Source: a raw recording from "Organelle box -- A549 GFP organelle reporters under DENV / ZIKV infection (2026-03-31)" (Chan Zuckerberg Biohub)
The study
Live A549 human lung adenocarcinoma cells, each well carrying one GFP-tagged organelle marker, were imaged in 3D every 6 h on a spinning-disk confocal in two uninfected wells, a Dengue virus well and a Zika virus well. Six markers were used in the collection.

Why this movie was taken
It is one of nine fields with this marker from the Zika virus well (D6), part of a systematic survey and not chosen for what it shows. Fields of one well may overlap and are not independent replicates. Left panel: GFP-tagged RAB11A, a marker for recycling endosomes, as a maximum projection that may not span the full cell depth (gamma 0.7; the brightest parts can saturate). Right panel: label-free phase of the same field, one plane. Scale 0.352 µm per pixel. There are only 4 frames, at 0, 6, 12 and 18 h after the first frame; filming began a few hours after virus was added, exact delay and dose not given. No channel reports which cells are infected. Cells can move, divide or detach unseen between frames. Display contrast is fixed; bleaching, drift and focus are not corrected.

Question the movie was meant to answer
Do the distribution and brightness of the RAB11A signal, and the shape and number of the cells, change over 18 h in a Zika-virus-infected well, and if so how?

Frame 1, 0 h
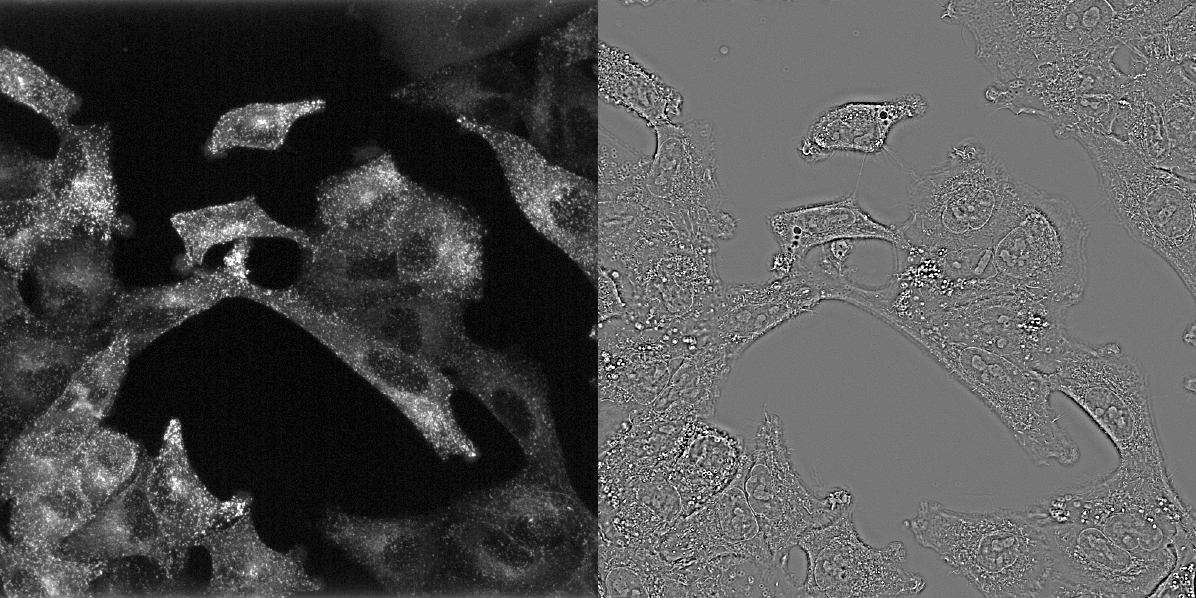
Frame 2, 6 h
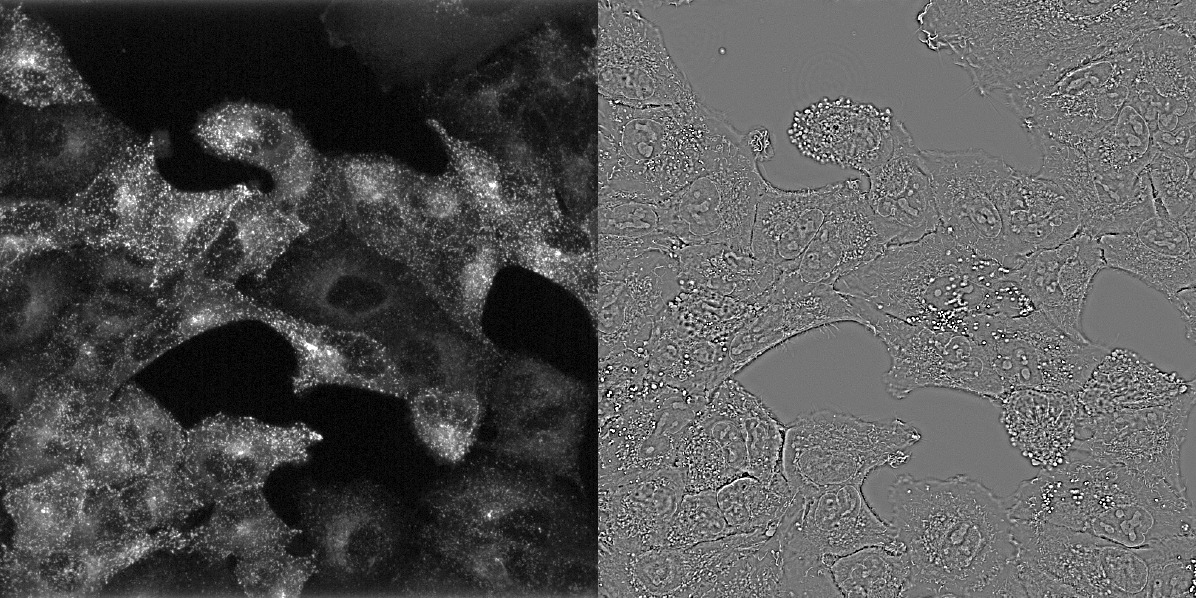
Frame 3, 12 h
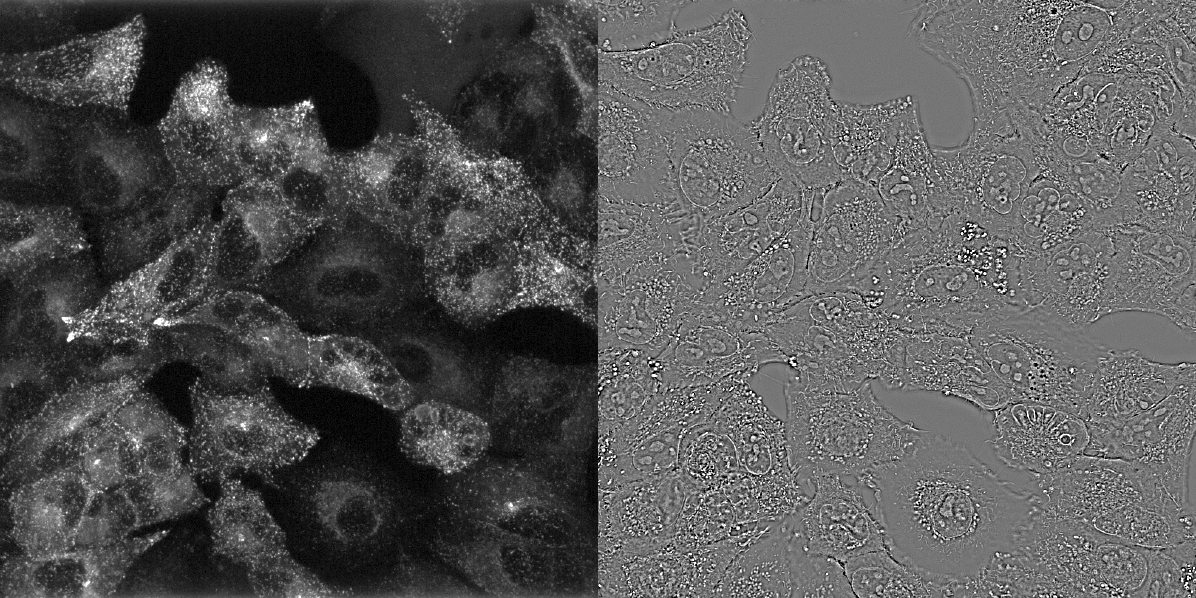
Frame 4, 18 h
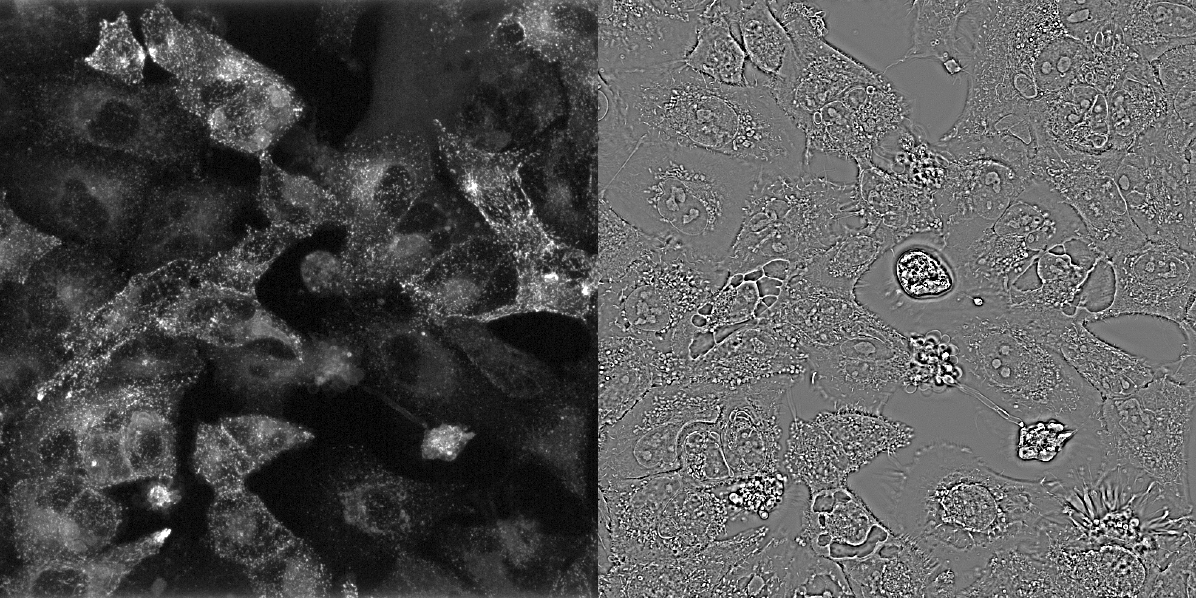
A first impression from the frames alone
Polygonal clear compartments with thin shared walls appear by 18 h. Seen: several sites hold large, clear, closely packed compartments in phase that were not evident at 12 h. At mid-left they coincide with narrow RAB11A-bright cells containing dark ovals edged by puncta. Packing with shared walls suits swollen vacuoles pressed together, but it also suits clefts opening between retracting neighbours. Established elsewhere: Zika can induce ER-derived vacuoles. Inference: the mid-left group along narrow cells may be intercellular, while those ringing nuclei may be vacuoles, so two processes may be mixed here.

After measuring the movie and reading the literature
Clear vacuoles appear in Zika-well cells by 18 h
At 18 hours three still-attached cells in one field of the Zika well hold large, clear, packed compartments around the nucleus that look like swollen vacuoles inside the cell, a known kind of Zika damage, although nothing in this movie shows that these cells are infected.

What could not be tested comes first: no label shows infection, ER or plasma membrane, no dextran was present, no depth sections are available, and scoring was not blind.

At 18 h three attached cells in this Zika-well field carry clear compartments with sharp bright walls, packed round the nucleus. At mid-left about ten meet at Y-junctions like foam; at lower centre a crescent and several rounder ones surround an island of nucleus and granules; at right a few large ones flank the nucleus. The same windows at 12 h hold none, nor do frames 1-3 elsewhere. Cells may have moved in between frames, so formation in place is inferred.

Vacuoles or gaps? RAB11A is dimmer over 17 of 22 compartments than around them (3 brighter, 2 equal), and 22 of 22 exceed four clean cell-free spots, some only narrowly. An empty space inside a cell gives this; blur over a narrow cleft could too. Layout is the stronger argument: one nucleus at the centre in 3 of 3 sites, including the mid-left one suspected to be intercellular. Elsewhere the evidence is mixed: one ZIKV_5 site has gap-like GFP (22 and 13).

Could processing have made it? The phase is one reconstructed plane, so it does not superimpose depths; reconstruction may exaggerate walls, but separate GFP dips agree. The GFP projection does mix depths, may miss part of the cell, and is gamma-scaled, so it cannot locate a compartment in depth. Four frames at 6 h hide the onset.

Similar compartments occur at 18 h in two other Zika fields and as one cell at the edge of a Dengue field, and in 0 of 2 uninfected fields. That is one well per virus. Against me, the automatic detectors failed or were unspecific; the third gave 90 hits at 12 h and 89 at 18 h, so the rise rests on the eye.

The best explanation is vacuolation inside cells, probably a late virus effect. Zika is known to cause ER-derived vacuoles and paraptosis-like death; ER origin here is analogy. Macropinocytic vacuoles arise in A549 under a drug, and stress unrelated to virus cannot be excluded from two control fields.

The record has no paper. Passages searched in papers on Zika in A549 did not describe these vacuoles; the original vacuole report could not be opened. What is left as new is the cell line and one Dengue-well cell: a known kind of damage, modest in interest. ER-marker fields and dextran would decide origin.

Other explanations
1. Clefts between neighbours (about 10 % for the main sites). For: the mid-left group follows narrow bright cells; projection mixes depths; ZIKV_5 seeds at 22 and 13 are gap-like. Against: one nucleus at the centre in 3 of 3 sites, septa thinner than cells, GFP above gaps. The first reader's two-process reading is not needed for the three main sites but is not excluded across fields.
2. Engulfed or dying cells lying in a vacuole (about 5 % for the main sites; more likely in ZIKV_1, where compact bodies lie in large spaces).
3. Macropinosomes or endosomes as the membrane source (about 25 %, given vacuoles). A549 makes Lucifer-yellow-filled vacuoles under a drug. Not separable here.
4. Stress unrelated to virus: light, crowding, reporter, well effect (about 30 % as cause). Only two uninfected fields were seen. Against: 0 of 2 at the same time and marker.
5. Artefact of phase reconstruction or focus (<2 %): GFP dips coincide on average.

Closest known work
Nearest opened: PMC6971992 (matching passages), a review reporting Monel et al. 2017: time-lapse and EM show extensive ER-derived vacuoles in Zika-infected cells ending in paraptosis-like death. Same: large vacuoles in live cells exposed to Zika. Differs: ER origin and infection established there, not here. What is left as new: A549 cells with this appearance, and one similar cell in a Dengue well.
PMC5470047 (Monel et al. 2017; tried, not in the open collection): known only through citing papers.
PMC9555206 (passages): Monel's cells were HeLa, foreskin fibroblasts and astrocytes; adds vacuoles in Zika-infected neural progenitors, more at 72 h, by EM.
PMC7508361 (passages): paraptosis-like vacuolation in Zika-infected human myoblasts, EM at 48 h; says most cell lines show it, citing Monel.
PMC9431523 (passages): Zika damage to A549 by impedance and light microscopy; no passage on vacuoles found.
PMC13288479: Zika in A549, aggresome-like clustering of replication vesicles; no passage on large vacuoles returned.
PMC9640912: live ER imaging in Dengue; no match for vacuole.
PMC9267113 (passages): macropinocytic vacuoles in A549 under jaspine B; same cell and similar look, no virus.

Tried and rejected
Detectors 1 and 2 failed their positive control, missing nearly all visible compartments, so their zeros mean nothing. Detector 3 found compartments but mostly scored nuclei and texture: 89 hits at 18 h in the main movie, against 90 at 12 h when none are visible, and 58 and 69 in uninfected fields. Its counts therefore do not support the rise and are not used. Its eight top-ranked tiles per field, viewed by eye, show compartments in the four virus-well fields (few in ZIKV_1 and DENV_7) and mainly nuclei, cell edges and one ordinary gap in the uninfected fields. No frequency per cell is given: cells were not segmented. Rejected for the main mid-left site: a separate process between cells.

